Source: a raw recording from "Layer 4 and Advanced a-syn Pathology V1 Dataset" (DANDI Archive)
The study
Alpha-synuclein preformed fibrils, which seed Lewy-like aggregates as in Parkinson's disease, were injected into mouse primary visual cortex (V1). Neuronal calcium was then imaged there in living mice, in layer 4 at 3-6 months after injection and in another mouse line at 11-13 months.

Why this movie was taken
It is one of many runs, not chosen for what it shows, collected to follow cortical activity after injection. It is a spontaneous activity run in live Scnn1a-Cre:GCaMP8s mouse 1303, 5 months after injection; the file does not say whether this mouse got fibrils or was a control. Two-photon imaging of GCaMP8s, targeted mainly to layer 4 excitatory neurons; it brightens when they fire and does not label aggregates. Left: fluorescence, fixed contrast. Right: same field, rise above each pixel's 30th percentile in this clip, 0% (black) to +77% (white); fine speckle is noise, embossed edges are tissue motion. Raw frames 1954-2553 of 3000, recorded at 10 per second, 4 averaged per movie frame (0.4 s); 150 frames, 0-59.6 s. Frames were rigidly aligned, resized and smoothed; bleaching is uncorrected. Scale not recorded; the picture may be rotated or mirrored.

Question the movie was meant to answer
Which cells, if any, change in calcium during spontaneous activity, when, and are the changes separate or shared?

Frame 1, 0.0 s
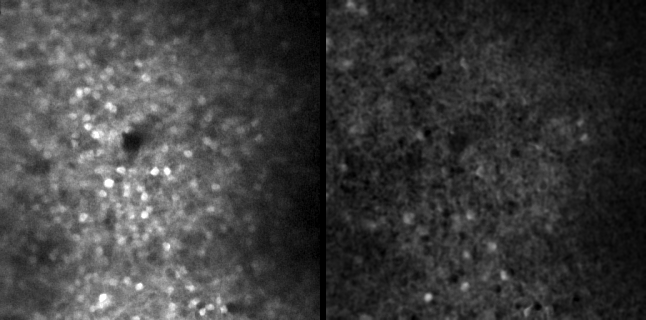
The tissue is primary visual cortex of a living mouse, where layer 4 excitatory neurons receive thalamic input and excite each other and the layers above, while local inhibition normally keeps their firing sparse. Many of these neurons carry GCaMP8s: spikes open voltage-gated calcium channels, calcium binds the sensor, and its fluorescence rises quickly and then falls over hundreds of milliseconds as calcium is cleared. Small round somata stand out from a haze of labelled dendrites and axons, and a dark gap among them is probably a blood vessel, which lacks sensor. A soma that is bright in raw fluorescence may simply hold more sensor, or more resting calcium, so activity has to be read from the rise above its own baseline.

By that measure the field is not at rest. The neuropil stands about 15% above its clip baseline, while only a handful of separate somata, mostly below the vessel, rise modestly further and most of the brightest cells do not. The run asks whether spontaneous firing, driven by ongoing thalamic and cortical input and by behavioural state, recruits these cells singly or together. Synuclein seeding could alter that balance, but this mouse's treatment is unknown and aggregates are unlabelled.

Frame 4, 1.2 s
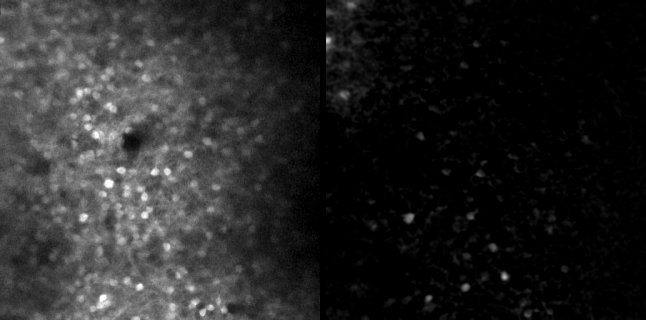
The layer 4 network is coming down from a shared rise while a few neurons fire on their own schedules. The neuropil haze, which pools calcium signals from many dendrites and axons, fades in steps from about 15% above baseline to none within about a second, probably the tail of a broader episode of input. The haze lingers longest in the tissue below the vessel, and this uneven fading makes a simple brightness or focus shift less likely, though not excluded.

The somata do not follow one time course. A cell beside the vessel and another far below it are brightest at 0.4 s, whereas a third, below and to one side of the vessel, peaks at 0.8 s; all three then dim. Their staggered peaks suggest separate spike bursts, with GCaMP8s fading as calcium is cleared. Meanwhile, a corner patch of neuropil and a few somata brighten at 1.2 s, possibly the start of a local shared event.

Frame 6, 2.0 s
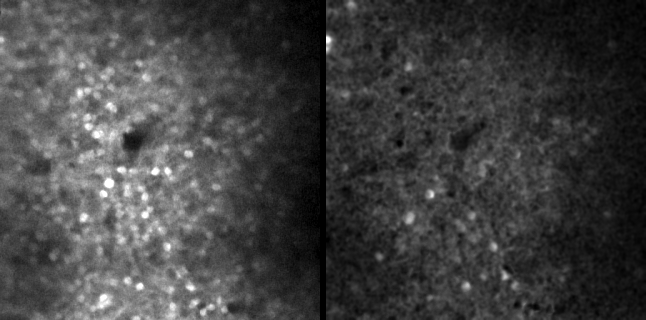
The layer 4 field enters a second, broader shared rise. Neuropil signal, nearly at baseline at 1.2 s, lifts faintly across the field at 1.6 s and clearly, by about a fifth, at 2.0 s. Common thalamic, cortical or arousal-related input engaging many dendrites and axons at once could produce this. However, the vessel, which carries no sensor, and the dim margin brighten at least in proportion, and look dark in the change map only because dim regions are damped there. Out-of-focus fluorescence or an overall brightness change therefore contributes. A depth shift is less likely, because the somata stay sharp and keep their contrast against the neuropil.

Most somata rise no more than the neuropil around them, so any shared spiking there is weak or unresolved. One neuron below the vessel brightens abruptly at 2.0 s, from no excess over its surroundings, suggesting a new burst. Its neighbour stays elevated throughout, consistent with repeated spiking, while another cell near the vessel loses its signal after 1.6 s. Individual timing thus persists within the common rise.

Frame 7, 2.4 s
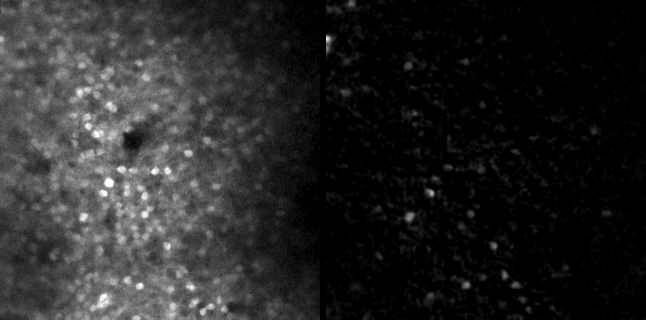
The layer 4 field loses its shared signal almost at once, while a few neurons keep calcium above their own baselines. The neuropil drops to baseline everywhere within one 0.4 s step, yet two neighbouring somata below the vessel, another farther down and a small scattered group beyond it stay elevated. The cell that brightened abruptly at 2.0 s is slightly brighter still, which supports a real burst, either continuing or slowly clearing.

So complete and even a collapse is fast even for GCaMP8s, whose signal normally decays over hundreds of milliseconds, and the sensor-free vessel and dim margin fall back with it. The somata keep their sharpness and contrast across the step, so a change of depth is not needed to explain it. A brief change in overall brightness or out-of-focus fluorescence probably contributed much of the 2.0 s rise, though a short synchronous input remains possible. The persistent somata are better evidence of neuronal activity, and they point to sparse, separate firing.

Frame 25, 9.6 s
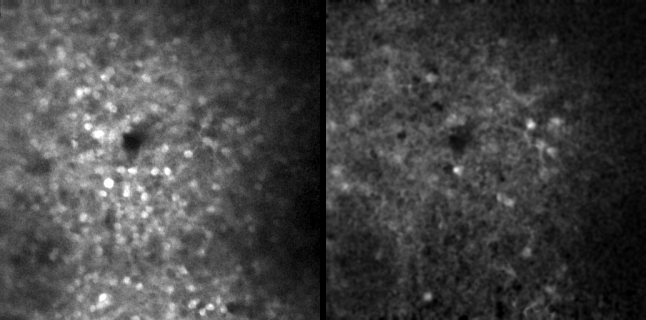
Layer 4 keeps firing sparsely for several seconds, recruits a scattered set of neurons together at 7.6 s, then joins a stronger shared rise. The field is almost silent at 3.6 s, apart from a few somata. One cell below the vessel, already active at 2.4 s, stays elevated to about 6.4 s, and the neuron touching it is the brighter of the two by 7.2 s; the first cell's long rise suggests repeated spiking. A cell on the far side of the vessel is bright at 6.0 s, at baseline by 7.2 s, and modestly raised again at 9.6 s, consistent with separate bursts.

At 7.6 s, as the haze lifts, at least four widely spaced neurons jump to a high signal within one 0.4 s step. They stay bright at 8.0 s, when the haze has vanished, so these are real bursts, probably sharing a trigger; each then fades at its own rate.

Neuropil signal climbs from 8.8 s and is raised by about 23% at 9.6 s, when a cluster of somata and branching processes to one side of the vessel stands out. Somata keep their contrast, so this multi-step ramp is a fair candidate for common input with local recruitment, although the vessel brightens equally and part of it is out-of-focus or overall light.

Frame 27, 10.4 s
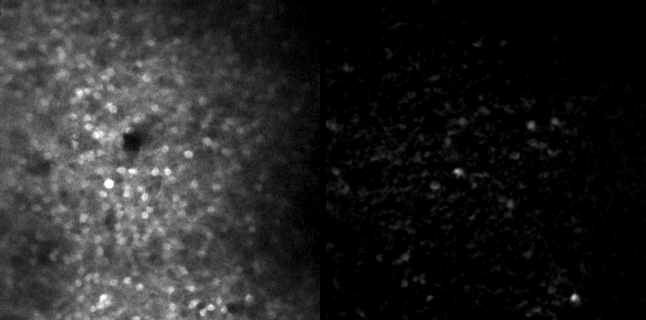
Layer 4's shared signal drops away while individual neurons keep, or begin, their own calcium rises. Neuropil falls by roughly half at 10.0 s and is at baseline by 10.4 s, a staged decline that fits common input ending and GCaMP8s clearing calcium better than the one-step loss at 2.4 s did. Somata keep their contrast throughout, so the branching processes that vanish with the haze probably lost calcium rather than left the plane, although overall or out-of-focus light also falls.

An active cell just beneath the vessel stays high at 10.0 s and only then dims, probably having kept spiking as the haze fell. Two somata in the side cluster fade but persist. Against this decline, a far neuron near the lower edge of the field appears at 10.0 s and remains bright at 10.4 s, consistent with a separate burst; another below the vessel rises weakly at 10.4 s.

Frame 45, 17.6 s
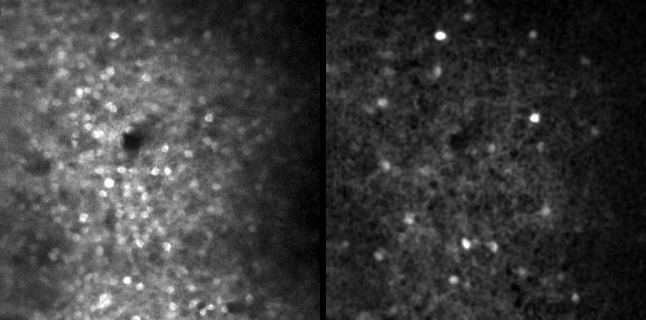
Layer 4 falls nearly silent, then builds a shared rise gradually while recruiting individual neurons at different moments. The cell just beneath the vessel bursts once more with a brief haze at 12.0 s, and by 12.8 s neuropil and somata are close to baseline. A neuron well above the vessel starts to rise at 13.2 s, peaks at 13.6 s and is still bright at 14.0 s with the neuropil fully quiet; its signal halves in about 0.9 s, a clear separate burst.

Neuropil signal lifts weakly across the field by 15.2 s and strengthens to 17.6 s, probably as sustained common or arousal-related input engages more dendrites and axons. Somata stay sharp, which argues against focus drift, but the vessel brightens in proportion, so overall or out-of-focus light may contribute. Within the rise, the uppermost bright neuron is strong from 16.0 s, and a neuron near the vessel peaks at 16.8 s and is already falling as another beside the vessel and a pair far below it appear at 17.6 s. The cell that was active through the first six seconds also joins at 17.6 s, whereas the one just beneath the vessel stays out, so shared input recruits a selective, changing subset.

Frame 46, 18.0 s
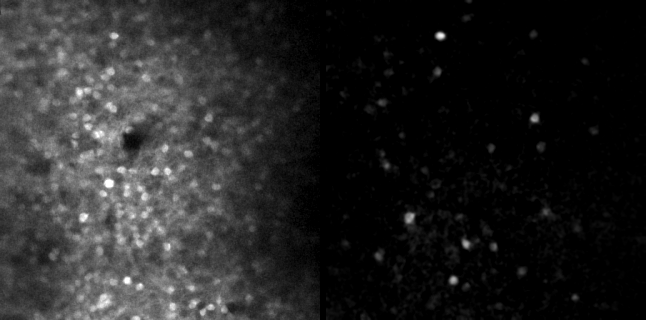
Layer 4's shared signal ends abruptly, leaving a scattered set of neurons with calcium still above their own baselines. The neuropil drops to baseline across the field within 0.4 s, with only a faint remnant around the active cells below the vessel. The somata keep their sharpness, so a focus shift is not evident. Even so, the loss is faster than calcium clears in single cells here: the neurons that burst at 17.6 s keep roughly two thirds or more of their signal across the same step. A change in overall or out-of-focus light therefore probably added to any real common input at 17.6 s.

The somata part ways as the haze falls. The neuron beside the vessel and the pair far below it dim but persist, consistent with calcium clearing after their bursts, while the uppermost neuron stays strongly bright. Another neuron, below and to one side of the vessel, nearly doubles its rise against the decline, suggesting fresh spiking. Individual firing therefore outlasts the shared rise.

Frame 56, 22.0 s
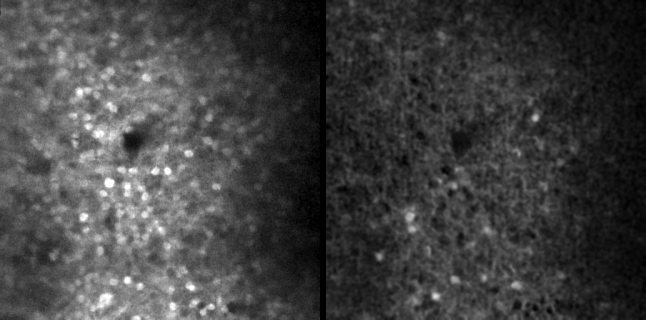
Layer 4 keeps a few neurons active in overlapping but separate bouts, falls nearly silent by 21.2 s, then shows a sudden field-wide rise at 22.0 s. The uppermost neuron flares again at 19.2 s and has dimmed sharply by 20.0 s, even though the neuropil haze is higher then, so its bout ended independently of the shared signal. The cell below and to one side of the vessel stays elevated, and its immediate neighbour joins it by 18.8 s; both fade by 21.2 s. The neuron beside the vessel outlasts them, probably because it kept spiking.

That cell below the vessel then fires first: it brightens abruptly at 21.6 s, in raw fluorescence too, when the haze is only a faint local patch in the tissue around and below it. By 22.0 s neuropil stands about 17% above baseline everywhere. The somata stay sharp and none dims, so the dark holes in the change map are cells that rise less than the neuropil, not cells lost from the plane. Common input spreading through the network is possible, but the vessel brightens as much, so overall or out-of-focus light contributes.

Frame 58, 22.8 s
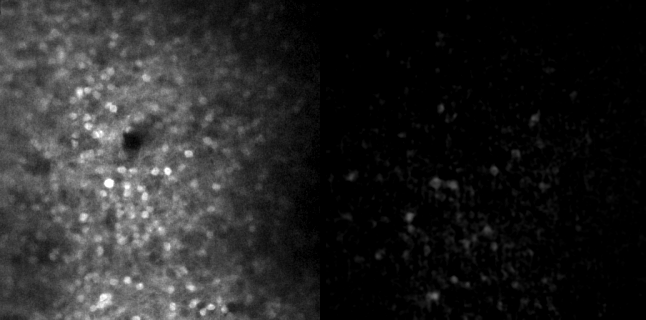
Layer 4 settles out of the shared episode, and a small, scattered group of neurons keeps calcium above baseline. The haze falls by more than half at 22.4 s, when somata and neuropil carry paired bright and dark edges that mark a small sideways movement of tissue, and is gone by 22.8 s. Movement of this kind moves brightness across edges but cannot lift the whole field, so it does not account for the 22.0 s rise. It does show that the animal probably moved, which leaves brief arousal-related input possible.

The adjacent pair below and to one side of the vessel stays raised through the motion and dims by 22.8 s, with GCaMP8s fading as calcium clears after its burst. A neuron on the far side of the vessel and another in the tissue below it fade similarly. Two somata just beneath the vessel now stand out modestly; one was already raised at 22.0 s, while motion hid the other's timing, so a joint onset cannot be claimed. Several somata near the lower edge lose most of their signal, consistent with calcium clearing.

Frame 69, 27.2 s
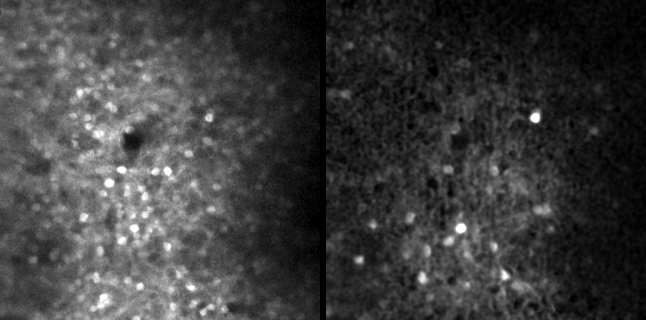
Layer 4 recruits a growing set of neurons whose calcium outlasts the flickering field-wide signal, and by 27.2 s several more fire strongly together. The neuropil haze rises at 23.6, 25.6 and 27.2 s but is nearly absent at 24.4-24.8 and 26.4 s. Embossed edges at 23.6 s mark slight sideways tissue motion, but that alone cannot lift the whole field, and the somata keep their contrast, so depth shift is not evident. Common input and overall or out-of-focus light remain mixed.

The somata give clearer evidence. Two neurons at the field's outer flank, below the vessel's level, stay raised from 23.6 s onward, and another nearer the lower edge strengthens by 25.6 s; all three persist without the haze, probably through repeated spiking. A soma just beneath the vessel rises modestly by 26.4 s.

At 27.2 s one neuron across the vessel, which began to rise at 26.8 s, becomes very bright, as do another well below it and a third near the lower edge, the first two also in raw fluorescence. That suggests intense bursts, perhaps sharing a trigger.

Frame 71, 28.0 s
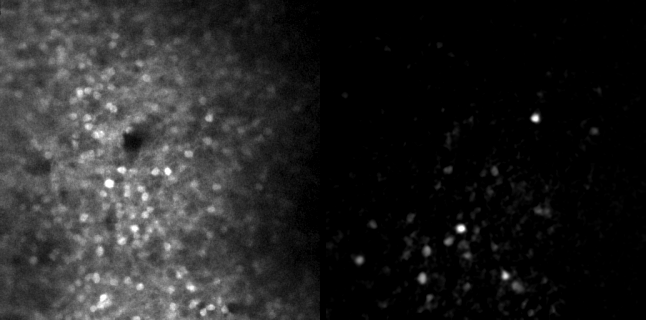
Layer 4's shared signal drains away over 0.8 s, while the neurons that fired strongly at 27.2 s keep high calcium. The neuropil falls steeply by 27.6 s and is at baseline by 28.0 s. These two steps fit common input ending and GCaMP8s clearing, though a change in overall or out-of-focus light could contribute.

The two brightest neurons, one across the vessel and one well below it, remain bright as the haze goes, and the third, near the lower edge, has only begun to dim at 28.0 s. This weakens refocusing as the cause of their sudden appearance and supports real bursts, probably with spiking continuing for part of this interval. Saturated display hides the highest peaks, so their decays cannot be compared closely, and their near-joint onset could still be chance.

Other somata diverge: the outer-flank neuron and several near the lower edge dim but persist, whereas one to the side of the lower strong cell nearly vanishes with the haze, so much of its apparent rise was probably shared background.

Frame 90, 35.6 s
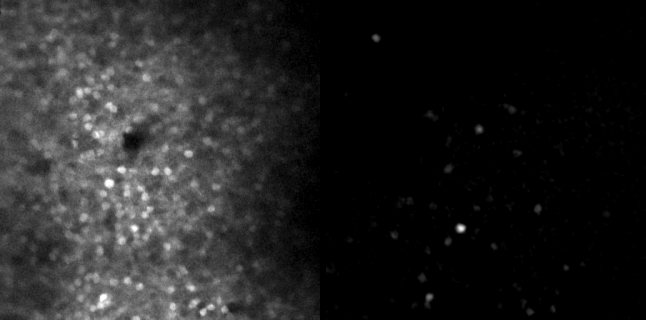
Layer 4 now separates the two brightest neurons that flared together at 27.2 s. The cell across the vessel fades by 30.4 s and is close to baseline by 33.2 s, while the one well below it stays bright through 35.6 s. Its signal dips at 28.8 s and recovers, then peaks again at 35.2 s as the haze vanishes, which fits repeated spiking rather than one slow decay, though saturated display hides some fluctuation. A shared trigger may have started both, but it did not set how long each fired.

Two somata near the lower cell strengthen by 30.4 s and stay raised to 34.4 s before fading, while a diffuse neuropil patch beside them glows at 30.4-32.0 s, suggesting local input or recurrent drive. A lower-edge neuron builds slowly and peaks at 34.0 s. A far corner neuron bursts abruptly by 33.2 s against weak haze and again at 34.8 s. The field-wide haze at 30.4 and 34.4 s carries embossed texture that marks slight tissue motion, which cannot by itself raise the whole field. By 35.6 s it is gone, and a cell beside the vessel stands out modestly, probably a separate burst.

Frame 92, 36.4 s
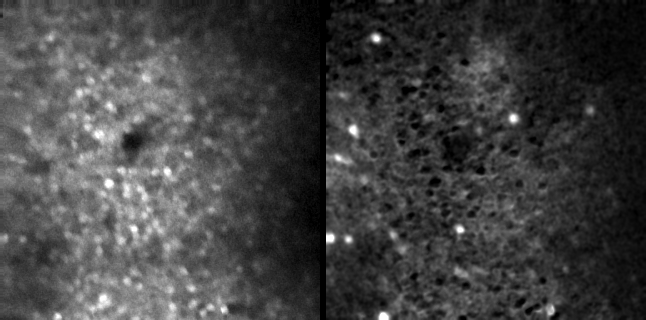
Layer 4 enters another movement-linked episode, in which a field-wide rise coincides with a real slip of the imaging plane. Neuropil lifts by 36.0 s and reaches about 20% above baseline at 36.4 s, while dozens of somata become dark holes and many blur in the raw image, losing about a tenth of their contrast. That pattern fits the plane moving off those cell bodies into surrounding dendrites and axons, not synchronous silencing. Earlier haze rose as high without such loss, so the slip need not explain all of it, and movement-related arousal could add real calcium: a neuropil patch above the vessel brightens more than its surroundings.

Several flank somata, another at the lower edge and one across the vessel become very bright at 36.4 s, a few also in raw fluorescence, with about eight starting in the same step. They may be bursting together, or may have just moved into the plane; whether they outlast the haze will help decide.

The long-active cell well below the vessel stays bright throughout, probably still spiking. The far-corner neuron, already raised at 35.6 s, brightens further, making renewed firing plausible. The cell beside the vessel fades, through calcium clearance or defocus.

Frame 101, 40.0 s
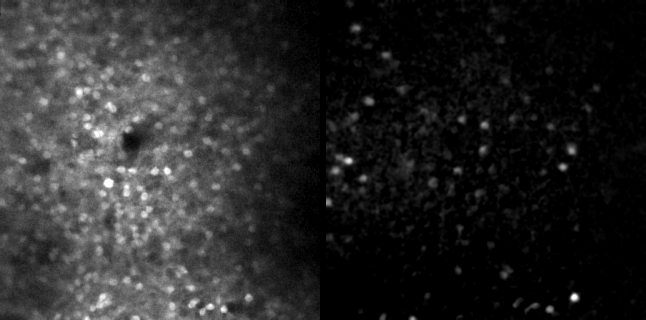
Layer 4 passes recruitment from one set of neurons to another during a long movement-linked episode, and several of these cells outlast it. The cells that flared at 36.4 s part ways: the far-corner neuron toward the top has lost most of its signal by 37.6 s and the long-active cell below the vessel has sunk to a low level by 37.2 s, whereas the one across the vessel and the lower-edge cell stay bright to about 38.0 s and a flank group persists longer still.

At 38.0 s about a dozen neurons across the field light up within one step, around the vessel, in the opposite flank and along the top, most peaking at 38.4 s. The plane is still displaced then, so refocusing may reveal some of them. Yet they fade over the next 1-2 s while somatic contrast recovers, with half-times near 0.9 s, which fits real bursts sharing a trigger, perhaps arousal. Others are staggered: one soma bordering the vessel fades by 39.2 s as another strengthens, and flank cells peak in succession.

Haze peaks at 39.2 s and is gone by 40.0 s. A flank pair and a far-corner cell, lit since 38.8 s beside the earlier corner neuron, remain bright, which better supports real spiking.

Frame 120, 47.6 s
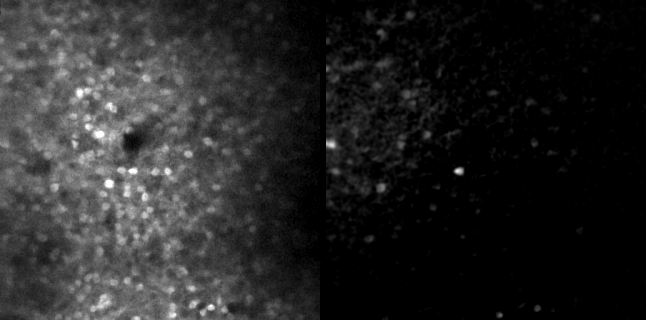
Layer 4 empties out the set of cells active at 40.0 s and hands activity to a few neurons near the vessel. The scattered somata lose most of their calcium by 42.4 s, though the field-wide haze at 41.2 s briefly intervenes. The flank pair separates: one member fades by 41.2 s while the other stays bright to 42.4 s, and a neighbour closer to the vessel rises by 41.2 s and declines after 44.0 s. Such staggering again favours individual bursts.

A neuron to one side of the vessel lights up at 42.8 s, stays bright to 46.4 s and is much dimmer by 47.6 s. The soma just beneath the vessel jumps at 44.8 s, halves by 46.4 s and jumps again at 46.8 s, staying strong at 47.6 s: two bursts, with the plane steady through the dip. A few other cells start at 46.8 s, with the strongest haze of this interval.

From 42.8 s, neuropil signal flickers mainly on one side of the field, above and beside the vessel, often while the opposite side is at baseline. That may reflect regional input, though tissue tilt is not excluded, and few somata there match it.

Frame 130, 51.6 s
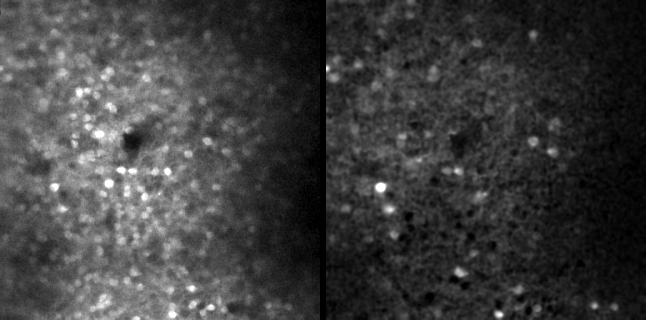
Layer 4 fires in two waves, the first a joint recruitment of scattered neurons. At 48.4 s up to nine neurons start in the same step, including one above the vessel and another at the field's outer flank that become very bright, the first also in raw fluorescence. The somata keep their focus, so this probably reflects common input reaching a selective subset. The neuron touching the first cell strengthens only at 48.8 s, and the pair dims together by 49.6 s, although light spilling between touching cells may blur their timing. The soma just beneath the vessel loses most of its rise by 49.6 s, so its second bout has ended.

The neuropil rise spreads over much of the field at 48.4 s, still stronger above the vessel, wanes by 49.6 s and returns by 51.6 s. A flank neuron below the vessel's level, modestly raised throughout, flares at 51.2 s, in raw fluorescence too, and its neighbour follows at 51.6 s. Somata elsewhere look dark at 51.6 s because they rise less than the neuropil while keeping their contrast, so a burst is likely, though its persistence is untested.

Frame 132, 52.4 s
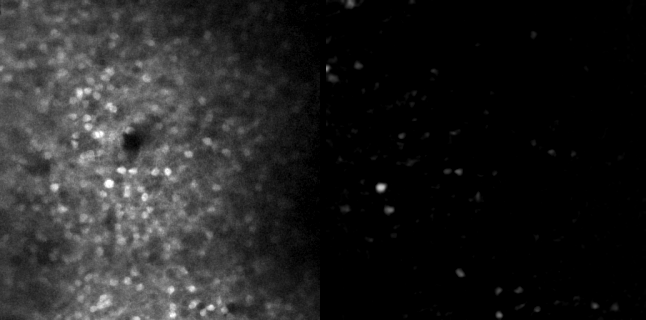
Layer 4 loses its shared signal over 0.8 s, while the flank neuron that flared at 51.2 s keeps high calcium. That cell stays very bright at 52.0 s and dims only partly by 52.4 s, in raw fluorescence too, and its neighbour fades more but remains visible. This persistence supports real bursts, with calcium clearing or spiking weakening afterwards.

The neuropil drops partway at 52.0 s, with embossed texture that marks slight tissue motion, and by 52.4 s it is at or below baseline almost everywhere. The somata keep nearly the same contrast across these frames, so no return from another depth is evident. The staged fall fits common input ending and GCaMP8s clearing, mixed with a drop in overall or out-of-focus light, since the sensor-free vessel dims in step.

A touching pair beneath the vessel and a soma lower in the field also dim but persist. One soma near the lower edge appears at 52.0 s and weakens by 52.4 s while the plane holds, so a brief burst is the likelier reading.

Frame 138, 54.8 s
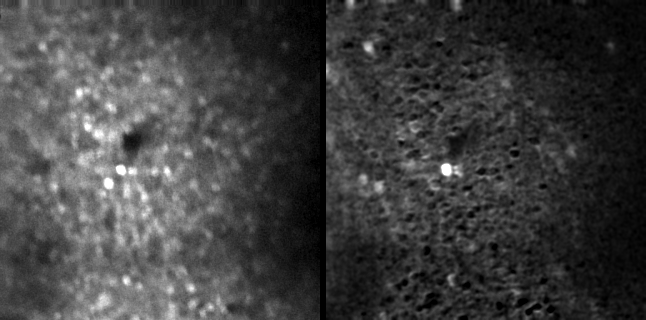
Layer 4 fires a relay of separate bursts as the shared signal rebuilds. The flank neuron that flared at 51.2 s fades further at 52.8 s, then holds a moderate rise from 53.2 s, suggesting renewed spiking. A nearby neuron joins at 53.2 s, peaks at 53.6 s and dims by 54.8 s. Across the vessel and above it, a neuron peaks at 54.0 s and has roughly halved by 54.4 s, just as another near the upper corner peaks.

The soma just beneath the vessel ignites at 54.4 s, while neighbouring cells are still sharp, and is still saturated at 54.8 s, in raw fluorescence too. An intense burst therefore fits better than refocusing, though blur enlarges it at 54.8 s.

The neuropil signal begins with embossed motion, becomes smoother by 54.0 s, then strengthens at 54.8 s as somata lose about a sixth of their contrast and the tissue blurs. Common or arousal-related input may contribute to the earlier rise, but a real depth shift accompanies the last step.

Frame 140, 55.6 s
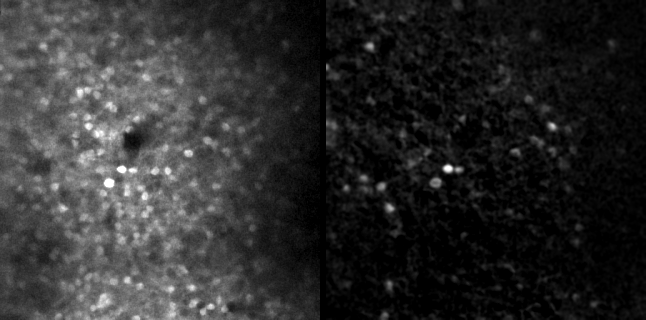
Layer 4 drops its shared signal and leaves a sparse set of neurons whose calcium outlasts it. The cell bodies are sharp again by 55.2 s, yet the neuropil is still about 16% above baseline then and only falls close to it at 55.6 s. The tissue's return to its usual depth therefore came first and does not explain most of the loss; common input ending, or a drop in overall or out-of-focus light, fits better.

The soma just beneath the vessel stays very bright through the refocusing, strengthening the case for an intense burst; its apparent shrinkage is partly blur clearing. Its touching neighbour rises to its own peak at 55.2 s and persists, so it is probably active as well, although spilled light could contribute. The cell below them rises as a ring, perhaps calcium sensor in cytoplasm around a nucleus that holds little, or a slight depth change.

Against the falling haze, a flank neuron below the vessel's level holds the rise it gained at 55.2 s, and others on the opposite flank stand out. Because they persist with the plane steady, fresh bursts are likely, though refocusing at 55.2 s may have exaggerated their onsets.

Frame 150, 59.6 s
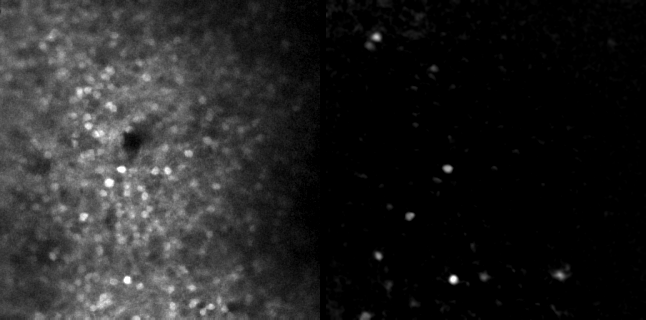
Layer 4 ends the clip with one more round of staggered bursts over a brief shared rise. The cells active at 55.6 s dim through 56.8 s, including both flank neurons; this decline while the tissue stays sharp fits calcium clearing after real bursts. The soma just beneath the vessel is modest at 57.6 s but very bright again at 58.4 s, probably a second burst. Its touching neighbour stays dark this time, so spilled light is unlikely to explain that cell's signal at 55.6 s.

Two neurons farther down appear strongly at 58.4 s, with the raw images still sharp, and dim by 59.6 s. A lower-edge neuron is only starting at 58.4 s and becomes the brightest as they fade. The haze, textured by motion, is gone by 59.6 s, yet these cells and an upper-corner pair persist. They may share a trigger, but their timing differs. Across the clip, sparse, changing and individually timed firing is the firmest finding; shared rises remain mixed with movement.

